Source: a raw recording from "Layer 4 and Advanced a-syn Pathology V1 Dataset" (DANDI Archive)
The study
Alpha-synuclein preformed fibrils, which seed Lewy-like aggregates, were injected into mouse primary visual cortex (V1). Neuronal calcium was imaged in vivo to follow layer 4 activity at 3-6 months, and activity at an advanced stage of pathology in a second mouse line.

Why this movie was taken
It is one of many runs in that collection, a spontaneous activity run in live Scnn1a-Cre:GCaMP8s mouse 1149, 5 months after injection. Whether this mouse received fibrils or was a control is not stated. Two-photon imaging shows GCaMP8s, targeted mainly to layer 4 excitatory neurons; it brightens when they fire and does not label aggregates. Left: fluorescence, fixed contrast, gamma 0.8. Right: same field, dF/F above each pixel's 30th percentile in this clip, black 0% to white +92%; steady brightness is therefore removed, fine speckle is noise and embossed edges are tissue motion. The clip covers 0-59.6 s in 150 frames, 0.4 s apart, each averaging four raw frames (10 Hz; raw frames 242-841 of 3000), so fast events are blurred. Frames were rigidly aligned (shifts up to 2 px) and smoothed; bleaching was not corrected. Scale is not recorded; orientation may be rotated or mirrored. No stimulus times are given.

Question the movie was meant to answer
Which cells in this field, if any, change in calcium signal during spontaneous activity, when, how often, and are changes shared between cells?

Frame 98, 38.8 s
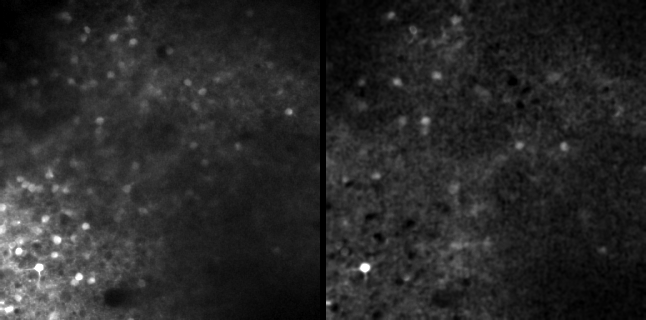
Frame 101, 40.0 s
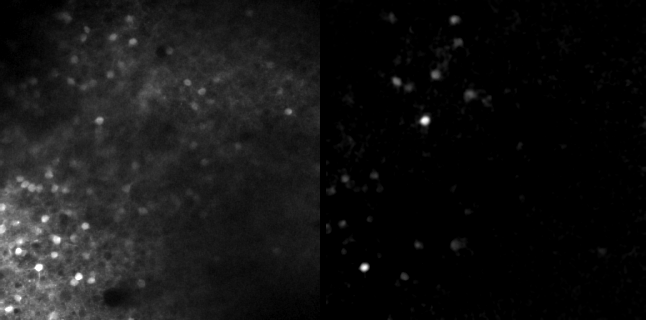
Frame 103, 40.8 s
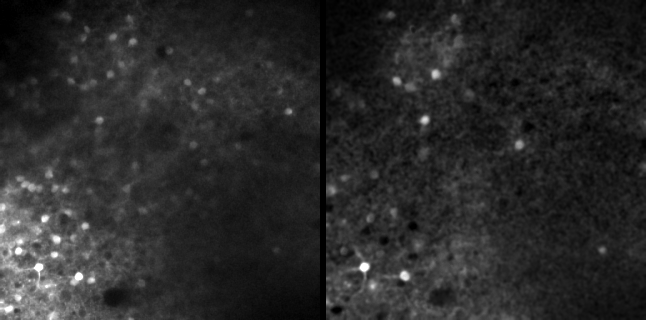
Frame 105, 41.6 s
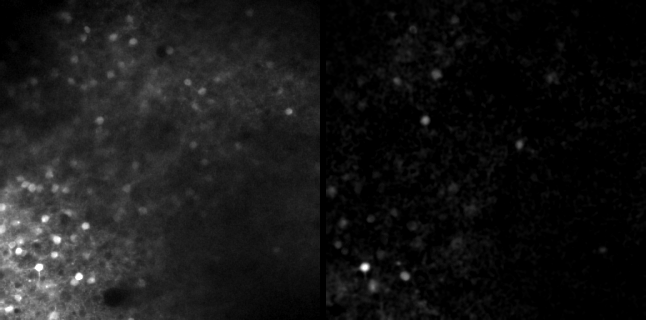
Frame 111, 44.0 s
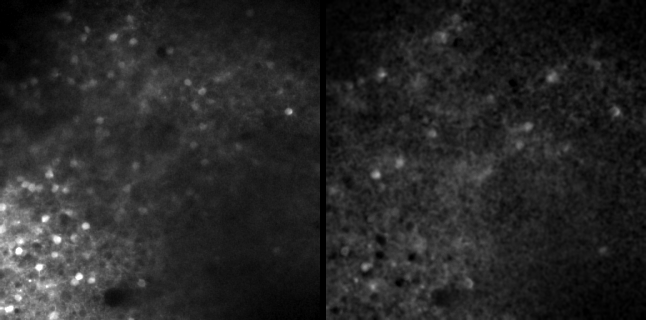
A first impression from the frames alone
An upper trio reactivated as a group about 18 s apart. Seen: three neighbouring somata are raised together around 34-35 s and surge together at 53.2 s, when most of the patch is dark. One member, with a weaker second, rises again near 57 s. Inference: the same members returning suggests common input or recurrent coupling. At 0.4 s resolution the order of firing is unknown, and two or three repeats may be chance.

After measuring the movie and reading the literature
Three neighbouring V1 neurons brightened together twice
In one minute of spontaneous activity in mouse visual cortex, three neighbouring neurons brightened together twice, about 19 seconds apart, but with only two repeats, and many other trios in the field doing as much, it is not clear that they form a special group.

Three neighbouring neurons brightened together in 2 events in one minute, at 34.4 and 53.2 s. What is seen: three separate somata rise within about a second, local neighbours stay flat, and the same curved process lights up beside one of them in both events. What is untested: cause, firing order and stability.

What counts against a special group comes first. Of 52,394 triples of active cells anywhere in the field, 84 recur at least as strongly as this trio, against four or five expected. Repeated co-activity is therefore widespread, and in the thresholded count 24 of 25 recurring triples were not local. Correlation does not rise at short distances. The members often act apart: A rises without C in 4 of 6 rises, C without A in 3 of 5; B and C share 4 of 5. The event near 57 s is mainly A with outside cells. In five other movies no local triple passed the jitter null.

In its favour, the trio ranks first or second among local triples in all six settings that include it. Its familywise p is 0.007-0.047 under circular shifts. Moving rises by only 1.6-4.8 s, which keeps the slow active epoch, gives 0.003-0.26, and most settings with small shifts miss 0.05. The trio was chosen after viewing, and the continuous test after a thresholded one that counted a single coincidence.

Could processing have made it? Averaging four raw frames blurs order and can make rises up to 0.4 s apart, or 1.2 s in my measure, look simultaneous. The 30th-percentile baseline comes from this clip, but I measured the left panel with a local ring. The one-minute excerpt is a fifth of the run, so two events cannot give a rate. A single optical plane cannot exclude axial motion; shifts in plane were under half a pixel. Both events survive removing 4 or 10 components of the quiet ROIs, but the 34 s event is lost with 20, which may also remove real activity. None of these would readily make three somata rise among flat neighbours.

I conclude that the co-rises are real and the reason is undecided. Shared input or a shared state within wider recurring co-activity is most likely; chance remains a serious rival, and local coupling cannot be separated from common input. Nearest known work is recurring spontaneous ensembles in layer 2/3 of mouse visual cortex (PMC8376248); only this single instance in a layer 4-targeted line is new. No source paper was found, and the mouse's treatment is unknown, so nothing follows about fibrils. All 3000 raw frames would settle recurrence.

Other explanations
1. Chance overlap within a raised-activity epoch (about 28%). For: 2 events only, post hoc choice, p 0.06-0.26 when rises move by 2.4 s or less with a 1.2-1.6 s rise, 0.03-0.07 with 0.8 s. Against: ranks first or second locally; p 0.007-0.047 under circular shifts.
2. Local recurrent coupling (about 10%, not separable here from common input). For: adjacency; B-C share 4 of 5 rises (circular p 0.013, jitter p 0.0009, uncorrected for choosing the pair). Against: A without C in 4 of 6; no excess correlation at short range (0.018 under 25 px, n 75 pairs); 24 of 25 repeated triples were not local.
3. Axial or in-plane motion (about 5%). Against: measured shifts near 0.1-0.4 px; neighbours flat; f121, 124, 127 resemble f134 in quiet-cell state but lack the joint rise. For: axial position was not measured. Removing quiet-ROI components leaves both events with 4 (min-z 3.50, 4.98) and 10 (1.82, 2.66; p 0.037 circular, 0.06 jitter), but with 20 components the 34 s event is lost (p 0.95). Twenty components from 150 frames may remove real activity, so this is not decisive either way.
4. Scattered or neuropil light (about 2%). Against: three separate peaks falling off by 7-10 px, and C is largest at 34 s while A and B lead at 53 s.
5. Fibril pathology: cannot be tested; treatment unknown.

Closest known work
Nearest: PMC8376248 (opened in passages): recurring coactive ensembles in spontaneous and evoked activity of awake mouse visual cortex, shuffle-tested. Same: repeated coactive groups without a stimulus change. Differs: layer 2/3, many repeats, weeks. Left as new: only this one instance in a layer 4-targeted line.
PMC5955581 (opened in passages): triplet motifs and correlations falling with distance in V1 layer 2/3. Differs: motif statistics over grating and grey trials.
PMC5911487 (opened in passages): single V1 cell stimulation reliably recruits under 1% of layer 2/3 neighbours. Differs: no layer 4 to layer 4 test.
PMC8643497 (opened in passages): fibril-seeded mice, correlations raised during whisking and unchanged when stationary, somatosensory layer 2/3.
PMC10774145 (abstract only): V1 ensemble photoactivation activates similarly tuned cells within 30 um.

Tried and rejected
Tests needed and their outcome. Local-triple recurrence: passed circular shifts, mixed under jitter. All-triple recurrence: did not single out the trio. A 30 px limit: trio not in the family, so not tested. State-component removal: survives 4 and 10, fails 20. Other movies: no general excess. Not run, unavailable: all 3000 raw frames, onset order at 10 Hz, axial position, visual tuning, behaviour, treatment.
Also: thresholded onsets gave 1 trio coincidence, p 0.02-0.04 uncorrected, because A's slower rise missed threshold; the continuous test was chosen afterwards. 57 s as a third event: rejected. Duplicate frames and saturation: none found.
Correction to my first draft: A without C is 4 of 6, C without A 3 of 5 (it said three times and twice).

